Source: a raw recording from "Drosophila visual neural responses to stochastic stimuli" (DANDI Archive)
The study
The authors manipulate ion channel expression in single cell types of the fly's motion-detection circuit, image neurons by two-photon microscopy while living flies view visual stimuli, and ask how the timing of excitatory and inhibitory inputs relates to the speed tuning of motion detection.

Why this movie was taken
It is one of many recordings collected to compare response dynamics between control and manipulated flies. This female Drosophila carries RNAi against the potassium channel slowpoke in Mi1, a medulla neuron that excites T4 direction-selective cells. Mi1 expresses GCaMP6f (brighter when calcium rises; 930 nm excitation). One greyscale fluorescence panel of the optic lobe. The clip runs 0-59.69 s of the excerpt (195 frames, about 0.31 s apart), each averaging 4 raw frames, which blurs fast changes; times assume 13 Hz (a series header says 3 Hz, taken to be an error). Raw frames 6879-7658 of 11577. Stimulus identity and times are not stored; horizontal stripes or uniform flicker are probably stray stimulus light. Stored frames appear already motion-corrected; 3 raw frames were moved back, leaving black parts. Smoothed by 1 px, fixed contrast, enlarged 2x, scale unknown; may be rotated or mirrored.

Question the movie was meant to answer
Does Mi1 calcium fluorescence change during the session, where, and with what time course?

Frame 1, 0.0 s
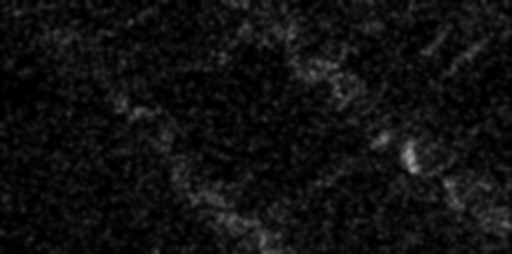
Mi1 neurons are columnar cells of the medulla, roughly one for each point in the fly's visual field. From other work, each Mi1 receives much of its input from the lamina neuron L1, whose glutamate acts through an inhibitory chloride channel, GluClα. Light reduces L1's release, so Mi1 depolarises to brightening, calcium enters, and its acetylcholine release excites T4 dendrites in layer M10. This is not the only route: GABA acting through Rdl channels also shapes Mi1's light response, and Mi1 keeps responding when GluClα is removed from it alone (PMC6845231). Mi1 branches mainly in layers M1, M5 and M9/10. Slowpoke, a calcium-activated potassium channel, helps repolarise membranes, so its knockdown might prolong or reshape Mi1 responses, and with them the timing of T4's excitatory input. One fly alone cannot test this without a control.

Here Mi1 arbors form two patchy, roughly parallel bands separated by a dim zone, as expected of cells that branch in discrete layers and cross the gap as thin neurites. Fine processes continue beyond one band but not beyond the other. The second is therefore probably where Mi1 ends, the output layer M9/10, and the first probably M5, with neurites running on toward M1 and the cell bodies. GCaMP6f is generally dim, consistent with low resting calcium, while two neighbouring patches in one band stand out. These could be more active arbors, or simply hold more indicator or lie better in focus; a single frame cannot separate calcium from expression.

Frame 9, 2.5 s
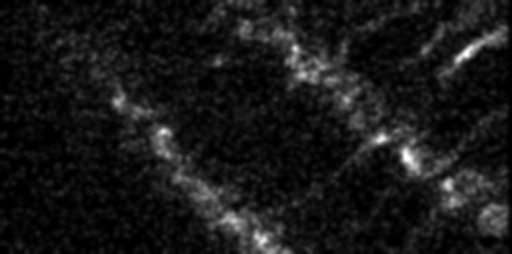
Mi1 neurons across many columns raise their calcium together. GCaMP6f climbs modestly to 1.3 s, is low again at 2.2 s, then about doubles by 2.5 s in both bands and in a process outside them. The dim zone stays dark, which argues against stray light flooding the field. A shared visual input is the likely cause: if the scene brightened, L1 would release less glutamate and relieve the inhibition of many Mi1 cells at once. The stimulus is unknown, however. A small shift in focus could also sharpen some structures, but it would hardly double the signal of every arbor in two separate layers.

The rise takes no more than about 0.3 s, too coarsely sampled to reveal any effect of slowpoke loss. A thin neurite runs from one bright patch across the gap toward the other band, supporting the view that single Mi1 cells link the two layers; it is already faintly traceable at 1.5 and 2.2 s and gains little at 2.5 s. That patch and its neighbour brighten with the rest, so calcium probably adds to their high baseline.

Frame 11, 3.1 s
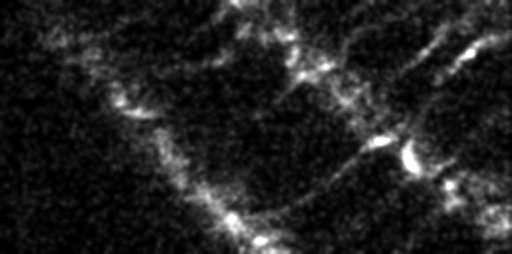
Mi1 arbors keep brightening for another 0.6 s, to about three times the level at 2.2 s, and the rise is best read as calcium entering many cells at once. Both bands, the linking neurite and the processes outside the bands all gain together, and the overall layout of bright and dim arbors is kept. A shift of the focal plane should brighten some arbors and dim others, because these layers are packed with arbors above and below the imaged slice.

Movement still changes details. A loose mesh in one band resolves into distinct strands, one patch in the opposite band is no brighter than at 2.5 s while its neighbour lengthens and brightens, and a rounded profile beside the bright patches loses its disc shape. Single structures therefore cannot be read as pure calcium.

One Mi1 neurite can now be followed from its bright swelling across the gap to the other band, strengthening the case that single cells link the two layers. Neurites do not grow this fast, so more of an existing process has become visible, through higher calcium, a better plane or both. The continued climb shows that drive persisted or GCaMP6f was still catching up; it cannot be read as slowed repolarisation after slowpoke loss.

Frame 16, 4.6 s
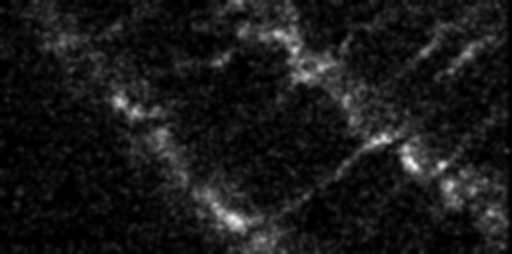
Mi1 calcium stays raised but uneven: the arbors dim by 3.7 s, partly recover at 4.3 s and dim again by 4.6 s, when both bands still carry about twice the signal they had at 2.2 s. This is one high phase of about two seconds with a dip inside it, rather than a flat plateau or a brief flicker. Fluctuating shared input could produce the dip and second peak, because both bands rise and fall together.

The outlines at 4.3 and 4.6 s match those at 3.1 s closely, with the bright patches and the neighbouring two-part swelling in place. The same slice of tissue is therefore mostly in view while its brightness changes, which favours calcium over focus. In living flies muscle contractions are known to move the brain, and small shape changes between frames probably come from this.

The last fall takes about 0.3 s in both bands, roughly compatible with GCaMP6f decay, and the neurite linking the bands stays visible. Two peaks about 1.2 s apart do not establish a rhythm, and they offer no usable measure of repolarisation without slowpoke.

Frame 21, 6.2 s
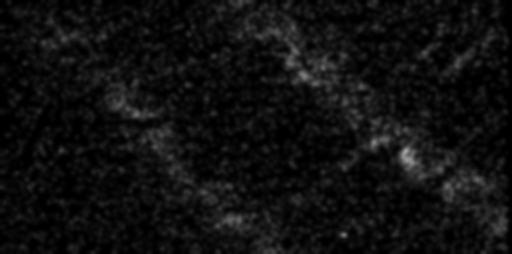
Mi1 arbors dim in both bands over about 1.5 s, which fits calcium falling across many columns at once, probably as shared excitatory drive wanes. If the scene darkened, L1 would release more glutamate and inhibit Mi1 again, but the stimulus is unknown. The fall is fast at first and then slows, returning to about the level of the opening frame. The band opposite the bright pair loses most of its signal, while one patch of that pair stays the brightest structure, perhaps because it holds more indicator or calcium.

The main arbors keep roughly their positions as they fade, so the fall is more plausibly calcium than loss of focus. A second thin process crosses the gap at 4.9 s, as it already did at 4.3 s, and fades with the rest. The linking neurite remains traceable until 5.8 s, then shrinks to a stub, so calcium probably falls in neurites as well as in arbors. The decline outlasts typical GCaMP6f decay, but gradually fading input could explain that as well as impaired repolarisation.

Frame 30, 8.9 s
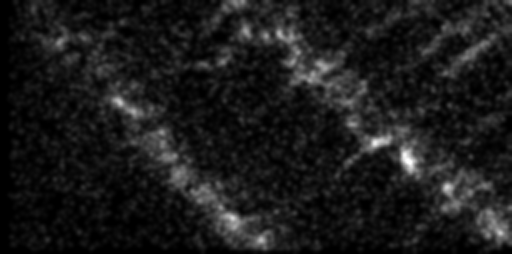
Mi1 arbors in both bands brighten twice, by 7.1-7.4 s and again at 8.9 s, with a dimmer phase between, so the decline to 6.2 s, which continued to 6.8 s, did not lead to lasting quiet. At 8.9 s many terminals brighten within about 0.3 s, while the bright pair keeps its place and the gap stays dark. This fits calcium rising across many columns, perhaps through shared release from L1 inhibition, but the stimulus is unknown.

Movement still confounds this. At 8.0 s the linking neurite spans nearly the whole gap while its terminals are dim; at 8.9 s the terminals are brightest, but only a short stub of neurite remains. A uniform calcium change would not reverse that contrast, so the imaged plane probably shifted or tilted. Black margins at 8.6 and 8.9 s also indicate lateral realignment. The continuous neurite strengthens the case that one Mi1 cell joins the layers, but the peaks cannot time repolarisation without slowpoke.

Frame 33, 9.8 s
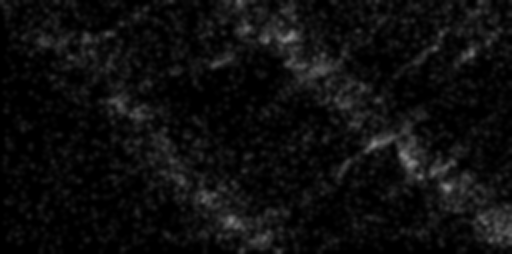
Mi1 terminals in both bands lose the signal they gained at 8.9 s, so that peak was brief rather than a sustained calcium plateau. The bright pair drops by 9.2 s, changes less to 9.5 s, then falls again with most arbors by 9.8 s. Calcium clearance after a shared input wanes could produce such a fall, at a speed roughly compatible with GCaMP6f decay, although the stimulus remains unknown.

Movement again accounts for part of it. The linking neurite spans nearly the whole gap at 9.2 s, just as its terminals dim, and is only a short length by 9.8 s. Its swelling narrows into a strand, while a terminal farther along the same band blurs into a diffuse patch. The faint haze in the gap also seems lower at 9.8 s, so less stray light or out-of-focus fluorescence may contribute. The decline therefore cannot show whether slowpoke loss alters Mi1 repolarisation.

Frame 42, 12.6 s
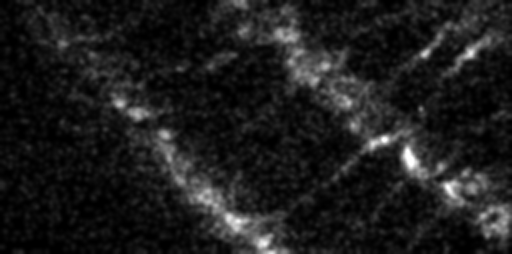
Mi1 arbors in both bands brighten in two fast steps: signal falls further to 10.5 s, rises by 10.8 s, stays moderate with fluctuations, dips by 12.3 s and nearly doubles within about 0.3 s to 12.6 s. The last step also brightens the linking neurite and the processes outside the bands, whereas at 8.9 s the arbors brightened while the far part of the neurite faded. Arbors and neurite rising together makes a cell-wide calcium increase across many columns the best reading, perhaps from shared relief of L1 inhibition, though the stimulus remains unknown.

Focus still affects details: a diffuse patch near the end of one band becomes a ring with a dark centre. A similar ring lies one column over, already visible at 10.8-11.1 s. Repeating within the arbor layer at column spacing, these are probably branches wrapped around each column's core rather than cell bodies. At 11.1 s another thin process spans the gap far from the first, then breaks up, suggesting that several Mi1 cells link these layers. The rise is too coarsely sampled to reveal a slowpoke effect.

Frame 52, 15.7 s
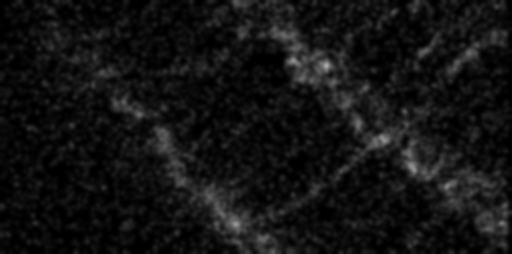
Mi1 arbors hold and slightly extend their raised signal to a peak near 13.8 s, dip at 14.2-14.6 s, recover at 14.8 s and fall below half the peak only by 15.7 s. Unlike the single-frame peak at 8.9 s, this high phase, begun at 12.6 s, lasts nearly three seconds, with both bands at least twice their level at 10.5 s. Calcium must have been kept up by sustained or repeated input shared across columns, since GCaMP6f alone would have decayed; the stimulus is unknown.

One arbor in the band with the bright patches gains more than most around 13.5 s, along with the neurites leaving it on both sides, so individual columns are not driven identically.

Movement shapes the details. The brightest patch opens from a compact body into a hook at 13.2 s, is compact again at 14.8 s, and is a dim cup at 15.7 s, when the linking neurite still spans nearly the whole gap. A shifted plane may therefore add to the final fall, but most arbors fade in place. The ring seen at 12.6 s fills into a patch, so its dark centre depended on focus. The uneven decline gives no clean repolarisation time without slowpoke.

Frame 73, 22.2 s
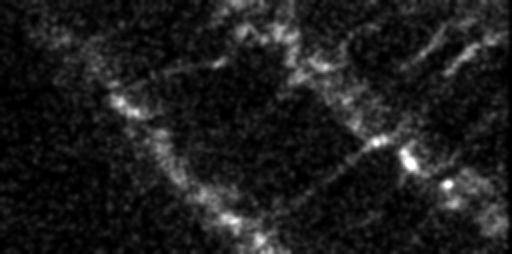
Mi1 arbors go through a low-calcium phase with one brief interruption, then brighten strongly. Signal in both bands falls to a low at 17.8 s, more than doubles by 19.4 s and is lost again within 0.3 s, and stays low through 20.0 and 20.9 s. It then doubles in about 0.3 s, by 21.2 s, and stays high through 22.2 s across arbors, the linking neurite and the processes outside the bands, while most of the gap stays dark. A shared input, perhaps relief from L1 inhibition, could lift many columns together, but the stimulus is unknown. Like the strong rises at 2.5 and 12.6 s, this one comes roughly ten seconds after the last.

Calcium is well supported: signal stays high over four successive frames although the arbor outlines shift a little between them, and the brightest patch shows a similar body and thin side arm when dim at 20.0 s and bright at 22.2 s. The linking neurite gains somewhat less than its arbors, perhaps because calcium enters mainly there. A second process with a bright swelling now reaches well across the gap, strengthening the case for several linking Mi1 cells. Without stimulus times, the rise says nothing about slowpoke.

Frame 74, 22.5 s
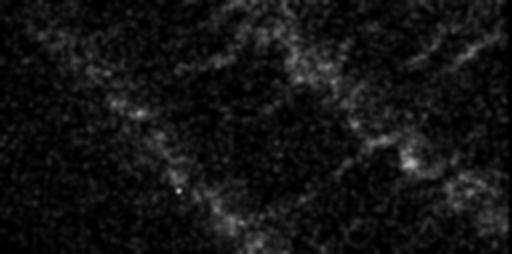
Mi1 arbors lose about 70% of their raised signal within about 0.3 s of 22.2 s, in both bands, the linking neurite and the processes outside the bands. Calcium clearing after a shared input stops is the simplest cause. The rate, about 4 per second, is fast for GCaMP6f but inside the 1-5 per second reported for its calcium release near room temperature (PMC5138832), so it leaves little room for calcium lingering afterwards.

The overall pattern of arbors is kept as well as expected when signal halves. Focus changes locally: the brightest patch goes from a compact body to an irregular patch with a curved arm, recalling its hook at 13.2 s, and the compact spot farther along the band gives way to a loose mesh. Movement may therefore sharpen the drop, but it need not explain it, because every structure in both layers dims at once.

Such a rapid loss offers no sign of prolonged calcium without slowpoke. Without a control and stimulus times it cannot exclude a smaller slowing of repolarisation.

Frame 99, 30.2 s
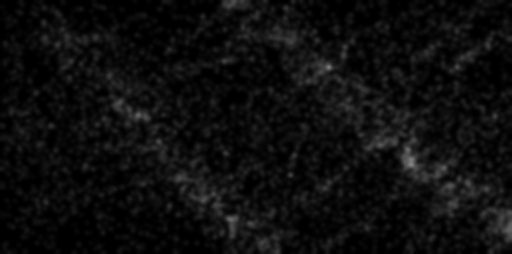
Mi1 cells stay in a mostly low state with small rises, and neighbouring columns take turns. Signal drops further in both bands by 23.7 s, recovers weakly by 24.9-25.2 s, fluctuates to 29.2 s and reaches a low at 30.2 s. No rise here approaches that at 22.2 s.

The rise is not uniform. At 24.9-25.9 s one broad mesh is strongest, and a patch across the gap in the opposite band stands out with it. By 27.7 s both have dimmed, while the linking neurite's swelling and the patch near that neurite's far end are brighter. Each arbor changing with a partner in the other layer is what single Mi1 cells with different inputs would show. A tilt of the brain could also shift the balance, but it has less reason to pick matched pairs. Different columns may have seen different parts of the stimulus, which is unknown, or been spontaneously active.

Focus changes at the ends: the brightest patch is a thin hook at 23.7 s, and by 30.2 s the swelling is a faint, diffuse strand. The small, stepwise declines say nothing about repolarisation without slowpoke.

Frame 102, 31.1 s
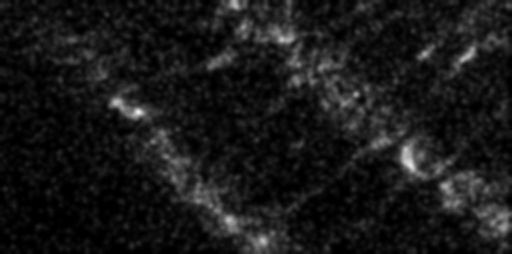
Mi1 arbors leave their low state in both bands, and most of the rise comes in about 0.3 s. Signal stays modest and uneven at 30.5 and 30.8 s, then by 31.1 s lifts sharply in terminals of both bands and in the processes outside them, while most of the gap stays dark. Calcium rising together across many columns fits this, perhaps through shared relief from L1 inhibition, but the stimulus is unknown.

Focus changes too: the linking neurite's swelling is a crisp, bright dash at 30.5 s but diffuse by 30.8 s, and the brightest terminal opens from a compact body into a crescent with a curved arm around a dimmer core. A similar cup shape, with the neurite spanning nearly the whole gap, accompanied dim terminals at 15.7 s. If the plane is comparable, the brighter signal now favours a calcium contribution. The neurite almost reaches the opposite band, again supporting one cell joining both layers. The rise cannot reveal repolarisation without slowpoke.

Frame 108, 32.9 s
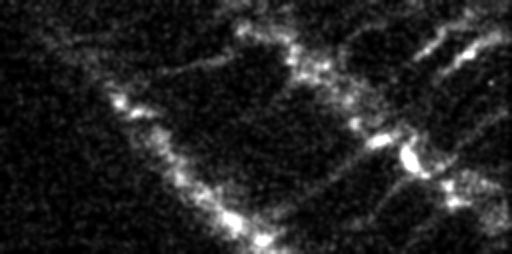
Mi1 arbors lose the 31.1 s signal within about 0.3 s, stay low until 32.3 s, then brighten in two steps by 32.6 and 32.9 s to well above the 31.1 s level. Calcium rising together across many columns is a good candidate: in the band opposite the brightest terminal, patches keep roughly their positions from 32.3 to 32.9 s while growing brighter, and most of the gap stays dark. Shared relief from L1 inhibition could drive this, but the stimulus is unknown.

Focus contributes too, because the brightest terminal changes from a crescent with a curved arm into a compact body during the last step. The neurites brighten with the terminals, as at 12.6 s. Besides the main linking neurite, others enter the gap from the brightest terminal and near the far end of the band, as expected if several columnar Mi1 cells cross between layers. The brief 31.1 s peak shows no prolonged calcium, but movement prevents timing repolarisation without slowpoke.

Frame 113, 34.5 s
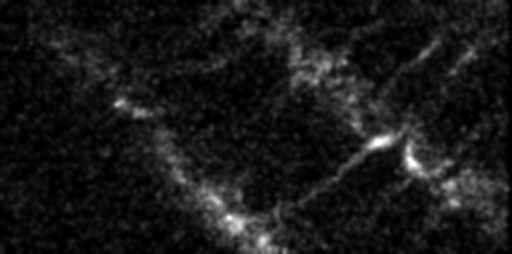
Mi1 arbors keep a strongly raised signal for about 1.3 s after the 32.9 s peak, then dim in both bands within about 0.3 s, by 34.5 s. An early drop by 33.2 s leads to a nearly level stretch at about four-fifths of the peak, and even at 34.5 s both bands remain about twice as bright as at 32.0 s. Calcium has therefore fallen only partway across many columns as a shared input wanes, though the stimulus is unknown. The level stretch outlasts GCaMP6f decay, so drive must have been sustained or renewed.

The cells do not fall equally. The linking neurite keeps the signal it had at 32.9 s, and its swelling stays bright to the end, while most other arbors lose signal. That cell may have received longer input, or the plane may favour it. Movement is visible as well, since the brightest patch thins from a compact body to a crescent during the last step.

The prolonged signal may reflect sustained input, and cannot be assigned to slowpoke loss.

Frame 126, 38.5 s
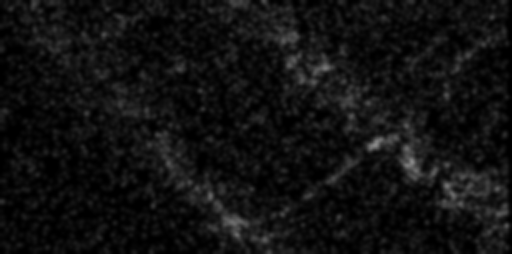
Mi1 arbors go through repeated rises and falls that weaken to a low state. Both bands are bright at 35.1 s, dim at 35.7 s, partly recover at 36.3 and 37.8 s with a low at 37.2 s between, and are faint by 38.5 s. Calcium rising and clearing together across many columns is well supported: the crescent-shaped patch, the linking neurite and the main patches of the opposite band largely keep their places as they brighten and dim. Fluctuating shared drive from L1 could do this, but the stimulus is unknown.

At 35.1 s the neurite spans most of the gap while its arbors are bright, and at 38.5 s it still spans most of the gap, more faintly, while many arbors are dim. Focus contributes to details, since the crescent blurs into a ragged patch at 37.2 s. Each fall takes no more than 0.6 to 0.9 s, so no sustained calcium plateau appears, but without stimulus times or a control this says little about slowpoke.

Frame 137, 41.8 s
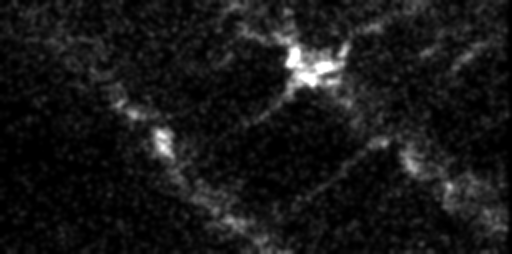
One Mi1 cell raises its calcium far above the rest, the clearest local response so far. After a low at 39.1 s and a modest, broader recovery by 39.7 s, one arbor brightens steeply from 40.0 s to at least six times its earlier level at 40.9 s, then stays within about 15% of that peak to 41.8 s. A patch in the opposite band, a neurite reaching into the gap toward it and a process leaving the bands on the far side rise with the same time course. Together they trace one column from an outer neurite through both arbor layers, so calcium rose through a whole Mi1 cell, perhaps with some contribution from a close neighbour.

Meanwhile the other columns stay low and several dim further at 40.3 s. Movement, focus or stray light should not single out one column this way. A stimulus confined to that column's small receptive field could relieve L1 inhibition locally; spontaneous activity is another possibility. The rise takes about a second, slower than GCaMP6f alone requires, suggesting sustained or repeated input. Slowpoke loss might prolong it, but only a control could show that.

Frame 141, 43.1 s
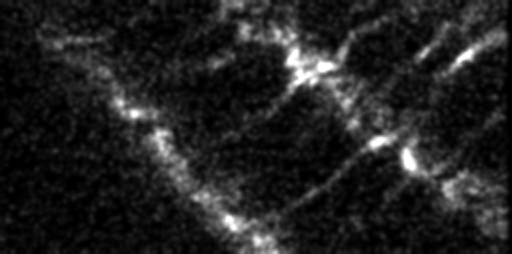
Mi1 activity spreads from one dominant cell to a rise across many columns. After a dip in nearly all arbors at 42.2 s, signal recovers by 42.5 s and climbs to 43.1 s in arbors of both bands, the main linking neurite and its swelling, and the processes outside the bands. Calcium rising together is the likely cause, perhaps through shared relief from L1 inhibition, because the main patches hold their places and the gap stays dark; the stimulus is unknown. Strong shared rises also began near 2.5, 12.6, 21.2 and 32.6 s, so a cause recurring about every ten seconds, such as a timed stimulus, is plausible.

The locally active arbor and the patch opposite dip together at 42.2 s and return almost to their 41.8 s levels by 43.1 s, as expected of two layers of one cell. Because all columns are rising by then, that cell's extra signal above its neighbours is shrinking. Its calcium has stayed high for about 3 s, through sustained input, the new shared drive or slowed repolarisation without slowpoke; only a control could separate these. The dip and recovery, about 0.3 s each, may partly be movement, and the neighbouring mesh sharpening at 43.1 s suggests some focus change.

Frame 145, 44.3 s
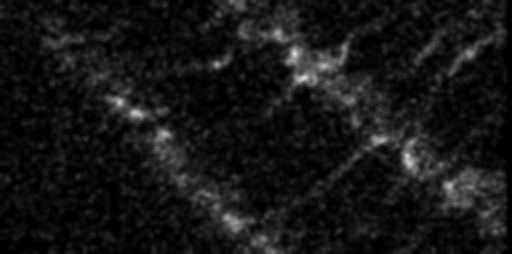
Mi1 arbors hold their shared rise for about 0.6 s, then lose it in both bands within the next 0.6 s. Terminals stay bright to 43.7 s, dim sharply by 44.0 s and fall further by 44.3 s, together with the linking neurite and the processes outside the bands. Calcium clearing across many columns as a common input wanes is plausible, because the main patches and the linking neurite largely keep their places; the stimulus is unknown.

The locally active arbor fades over the same steps, keeping its branched outline, and its neurite into the gap shortens to a stub. By 44.3 s it no longer stands far above other terminals, so its response lasted roughly 4 s but was not indefinite. Its late fall with the rest suggests that shared drive helped sustain it, which weakens the case for slowed repolarisation without slowpoke, though it does not exclude it. Focus also shifts: the compact terminal opens into a crescent, and a thin process crosses the gap near the band's far end only around 43.7-44.0 s.

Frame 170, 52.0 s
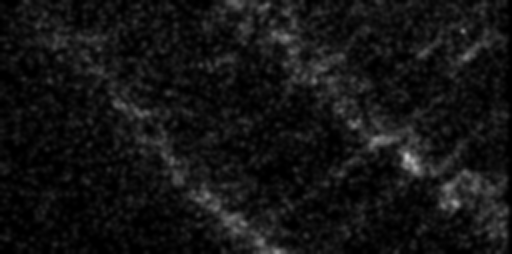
Mi1 cells settle into a mostly low-calcium state, and the locally active arbor joins them. Both bands stay partly raised to about 45.2 s, then drop by 45.5 s. By then the active arbor is a faint mesh and its stub into the gap has almost vanished, so its calcium response, begun near 40.0 s, ended within roughly 5 s. It does not stand out again at 50.8 s, which fits a transient response and argues against permanently greater expression as the cause. Its partner patch in the opposite band fades over the same seconds.

Both bands are lowest near 47.4 s, remain low with small fluctuations to 50.5 s, recover weakly at 50.8-51.1 s and partly fade by 52.0 s. Weak shared drive could explain the recovery, but the stimulus is unknown and fine strands in the mesh at 50.8 s suggest some refocusing. The crescent-shaped patch is generally the brightest structure, probably from more indicator or higher resting calcium. The return to low signal shows no lasting calcium elevation without slowpoke, but milder slowing remains untested.

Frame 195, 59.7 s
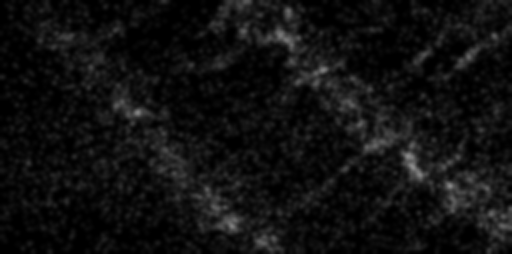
Mi1 cells make one more strong, shared calcium rise, fall to their lowest state and recover briefly. Both bands, the linking neurite and the processes outside the bands nearly double within 0.3 s at 53.2 s, stay high in every frame to 54.8 s, then fall to a faint state by 56.0 s that is deepest near 58.2 s. A modest recovery peaks at 59.4 s and is already fading at 59.7 s. The rise comes about ten seconds after the last shared one, which fits a timed cause such as a repeating stimulus; relief from L1 inhibition could carry it, but the stimulus is unknown.

Calcium is well supported here: the brightest patch has a similar body and curved arm at 53.2 and 58.5 s, yet is far dimmer the second time. Movement is plain at 54.5 s, when that patch forks and the opposite band spreads from crisp lobes into a broad mesh, but the signal hardly changes. Even a marked shift of the imaged plane therefore does not by itself dim the arbors. Their return to low signal by 56.0 s shows no lasting elevation without slowpoke; subtler slowing needs stimulus times and controls.

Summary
Mi1 neurons are columnar medulla cells. From other work, light reduces glutamate release from L1, relieving Mi1 of inhibition, with GABA channels contributing (PMC6845231); calcium then enters, and Mi1 excites T4. Here Mi1 arbors form two bands, probably layers M5 and M9/10, joined by thin neurites.

GCaMP6f signal rose and fell repeatedly in both bands together. Six high phases stood out, at 2.5-4.6, 12.6-15.4, 21.2-22.2, 32.6-35.4, 42.5-44.9 and 53.2-54.8 s, with onsets 8.6-11.4 s apart: a recurrence of about 10 s. Smaller rises at 8.9, 19.4, 31.1 and 36.3 s lasted about one frame. Many steep rises took about 0.3 s. From 40.0 s one cell brightened alone, through both layers and its neurites, and faded by 45.5 s. The lowest signal came near 58.2 s, and a brief recovery at 59.4 s was fading as the clip ended.

Shared, timed visual drive is the likely cause of the high phases. The brain also moved, changing arbor shapes and the visible length of neurites, but movement does not explain the main brightness changes.

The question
Yes for whether, where and when; not for slowpoke. Mi1 fluorescence rises about 3.5-fold between low and high states in arbors of both bands, about as much in processes outside the bands and somewhat less in the main linking neurite, while the tissue-free background does not follow. Calcium is the main cause: the pattern of arbors is largely the same in low and high states, low states are not blurrier, and when the plane clearly shifted at 54.5 s the signal stayed high. Movement still confounds single structures and single frames. Falls could be fast (about 70% of the raised signal in 0.3 s after 22.2 s), so no lasting elevation appears. Response latency and decay cannot be measured without stimulus times. One control fly viewed for comparison also fluctuates, but contrast and stimulus segment differ, so no slowpoke effect can be claimed.

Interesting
1. One Mi1 cell responded almost alone (40.0-41.8 s), at least six-fold, before the shared rise at 42.5 s. Its arbors in the two layers share their departures from the other columns, also more weakly outside this event. A stimulus within its receptive field, spontaneous activity or differing slowpoke loss between cells could explain it. I am confident of the single-column calcium rise, not of its cause. Map receptive fields, record in darkness and compare controls.

2. The shared high phases recur about every 10 s. A similar recurrence is stronger in another slowpoke-knockdown fly and a NaChBac fly, but not clear in the control or two other flies. A stimulus alternating about every 5 s, as used on Mi1 elsewhere (PMC6845231), could produce it; a brain rhythm is less likely. Confidence in the recurrence is moderate, because only six cycles were seen. Recover the stimulus log and align the trials.

3. Arbor and neurite signals can separate briefly: between 8.0 and 8.9 s the bands brightened while the far part of the linking neurite faded. Over the whole clip they rise and fall together, so a tilted plane is more likely than calcium compartments; confidence is low. Co-express a calcium-insensitive red marker and image fast volumes.

